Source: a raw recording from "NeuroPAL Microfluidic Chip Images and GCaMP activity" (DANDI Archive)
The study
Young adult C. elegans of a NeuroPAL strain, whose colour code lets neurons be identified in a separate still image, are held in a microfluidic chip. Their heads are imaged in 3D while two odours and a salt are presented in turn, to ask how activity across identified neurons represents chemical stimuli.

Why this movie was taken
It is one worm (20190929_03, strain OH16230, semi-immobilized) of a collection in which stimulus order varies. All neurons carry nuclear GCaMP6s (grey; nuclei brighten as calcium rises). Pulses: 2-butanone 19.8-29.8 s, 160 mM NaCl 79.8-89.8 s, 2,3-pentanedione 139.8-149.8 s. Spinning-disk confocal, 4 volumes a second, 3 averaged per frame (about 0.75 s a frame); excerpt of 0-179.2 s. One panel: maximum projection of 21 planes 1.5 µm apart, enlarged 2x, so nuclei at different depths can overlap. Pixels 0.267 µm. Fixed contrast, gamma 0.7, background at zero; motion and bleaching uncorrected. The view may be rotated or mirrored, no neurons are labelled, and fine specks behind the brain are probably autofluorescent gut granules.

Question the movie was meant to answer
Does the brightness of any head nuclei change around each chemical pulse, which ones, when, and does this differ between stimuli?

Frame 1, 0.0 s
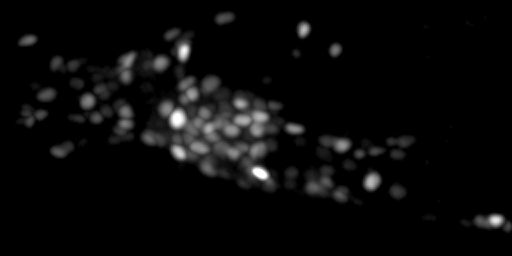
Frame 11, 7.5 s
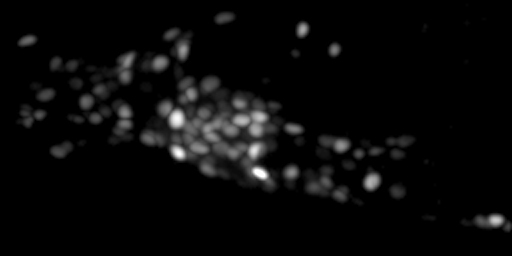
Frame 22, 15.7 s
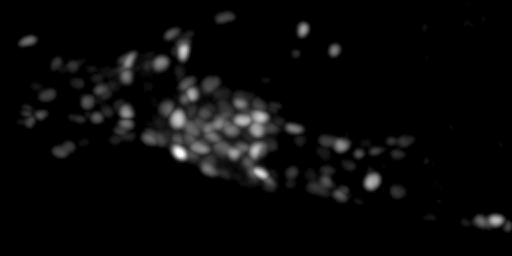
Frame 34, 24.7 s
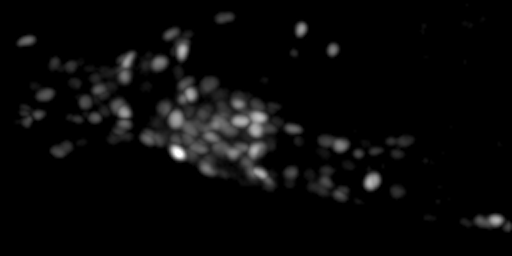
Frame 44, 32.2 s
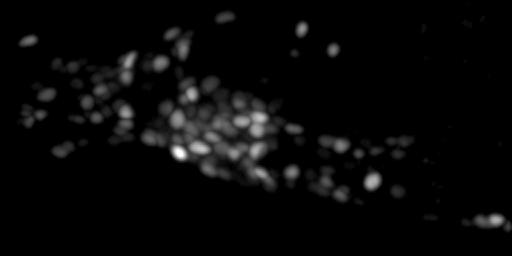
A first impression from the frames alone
A slow alternation between two neuron sets, separate from the roughly 20 s cycle. The frames suggest a second, slower opposition that the notes do not state. The large anterior and posterior-edge neurons are very bright at 0 s, fade over about 20 s, stay lower until about 51 s, then climb to very bright by 64-71 s. The 'persistently brightest' nucleus does the reverse: moderate at 0 s, at the display ceiling from about 15 to 45 s, fading from 51 s and dim by 66-71 s. A neuron at the anterior margin of the mass and an elongated one toward its rear roughly follow this nucleus, while small central cells and the neuron beside the large anterior one roughly follow the opposite set. Meanwhile the pair behind and outside the mass keeps cycling with peaks about 13-28 s apart. Opposed motor-command states are known in other worms; a fast alternation riding on a slower one is my inference. After about 71 s the first set never fully returns, so only about one slow cycle is seen.

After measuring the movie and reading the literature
Slow two-sided brain switch beside faster rhythm
In one held worm, some head neurons dim while others brighten and the two then swap back about 50 seconds later, while a separate pair of cells keeps alternating about every 20 seconds; closely similar switching is already published in worms.

NeuroPAL identities, behaviour and stimulus-free recordings are not available here, so the cause and the neuron names are untested.

The head ganglia of this worm show one slow, two-sided swing that is real. A set that includes the large anterior and posterior-edge nuclei starts bright, fades from about 8-10 s, stays low to about 52 s and climbs again, with half-rise at 57-61 s in 7 nuclei. The nucleus below the large anterior one does the reverse. The three brightest nuclei hit the display ceiling, so I relied on cells that never clip. ROIs 24, 25 and 36 fall and rise together and oppose ROIs 2 and 20; the three pairs listed have r = -0.92 to -0.97, or -0.72 to -0.87 without bleach correction. After linear detrending, 13 of 39 other unclipped nuclei follow this set and 9 of 39 oppose it, above the null of about 6 each. Without detrending only 6 and 6 pass, no better than the null limit, so how widely the brain takes part is less certain than the opposition itself. Clipping, three-volume averaging and in-plane drift do not explain it; the maximum projection leaves small depth shifts possible, and the excerpt hides what came before 0 s.

A faster rhythm is separate. A cell behind the mass and a dorsal cell alternate (r = -0.97), peaks 13.5-28 s apart. The slow signal explains almost none of the fast cell, and the reverse.

Some first-reader details need changing. The elongated cell in the mass does not belong to the second set; it jumps at butanone offset. One fall and one rise are not a 'cycle'. The first set does come back.

With a blind criterion, opposed slow sets exceed the null in 5 of 5 other worms, but a sustained fast antiphase pair appears in only 2 of 5. Cells were not matched.

The best reading is the known motor-command opposition beside faster dorsal-ventral head-motor antagonism. Work on restrained worms identified such pairs, slow bistable AVA/RME and faster SMDD/SMDV (PMC13661047); earlier work on immobilized worms described fast SMD and RME oscillators within slow command states (PMC7014571). Nothing clearly new is left.

One lead: here the fast pair is similar in both slow epochs. With 8 peaks, and with apparent gating elsewhere at only p = 0.07-0.075, it is weak. The linked papers could not be read.

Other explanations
1. Clipping, bleaching, drift, depth overlap or processing only (about 5%). For: ROIs 0, 1, 2 hit the ceiling; nuclei 16, 23, 27 drift monotonically, probably in depth; maximum projection cannot exclude local depth shifts. Against: registration shifts are only about 2 px; distant unclipped nuclei swap sign together; a monotonic loss cannot give fall then rise. Three-volume averaging (0.75 s) is far faster than these changes. The excerpt starts at raw frame 163, so the state before 0 s is cut off, which can make one switch look like the start of a cycle.
2. Slow sensory response or after-effect of butanone (about 15%). For: the low epoch overlaps the pulse, and in other worms several state switches fall near pulses. Against: the fall begins before the pulse.
3. Both time scales are one component (about 3%). Against: regression; set A vs ROI 32 r = -0.21.
4. Which set is forward cannot be decided without labels; this does not change the explanation.

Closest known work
NEAREST: PMC13661047 (opened): restrained C. elegans in a chip; a NeuroPAL-GCaMP6s strain used to identify an anticorrelated, long-lasting, bistable AVA/RME pair weakly tied to stimulus onset, and an antagonistic SMDD/SMDV pair with 'moderately faster dynamics'; the captions of Figure 1h,i cover these clusters, and Figure 1 supplement 1 shows them under buffer only. Same: two opposed systems at two time scales. Differs: bacterial pulses, tetramisole, identities known there. Left as new here: nothing beyond another set of worms under other stimuli.

PMC7014571 (opened): immobilized worms; a brain-wide forward/reverse cycle of about 0.05 Hz with faster antagonistic SMDD+RMED and SMDV+RMEV+VB01 oscillators, slowed about tenfold by immobilization and reduced in reverse states. Differs: here the fast pair is similar in both slow epochs.

PMC8570696 (not opened; abstract): RIM stabilises forward and reverse states. Related only.

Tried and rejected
PCA without detrending did not split cleanly: PC1 drift/bleaching-like (43%), PC2 slow opposition (36%), PC3 fast cycle (6%). Automatic picking of the strongest slow pair chose late sensory-like cells (40/52, r = -0.57) and was dropped. Hand-picked slow sets in other worms (r -0.21 to -0.89) were replaced by the blind criterion of a check. The earlier pair count (41 pairs vs null 11) is not used as the main evidence because pairs sharing a cell are not independent. A claim that oscillators are gated in other worms was withdrawn after shift tests gave p = 0.07-0.075. The phase-randomised null treats nuclei as independent, so shared drift could inflate excess counts; detrending reduces but does not remove this.

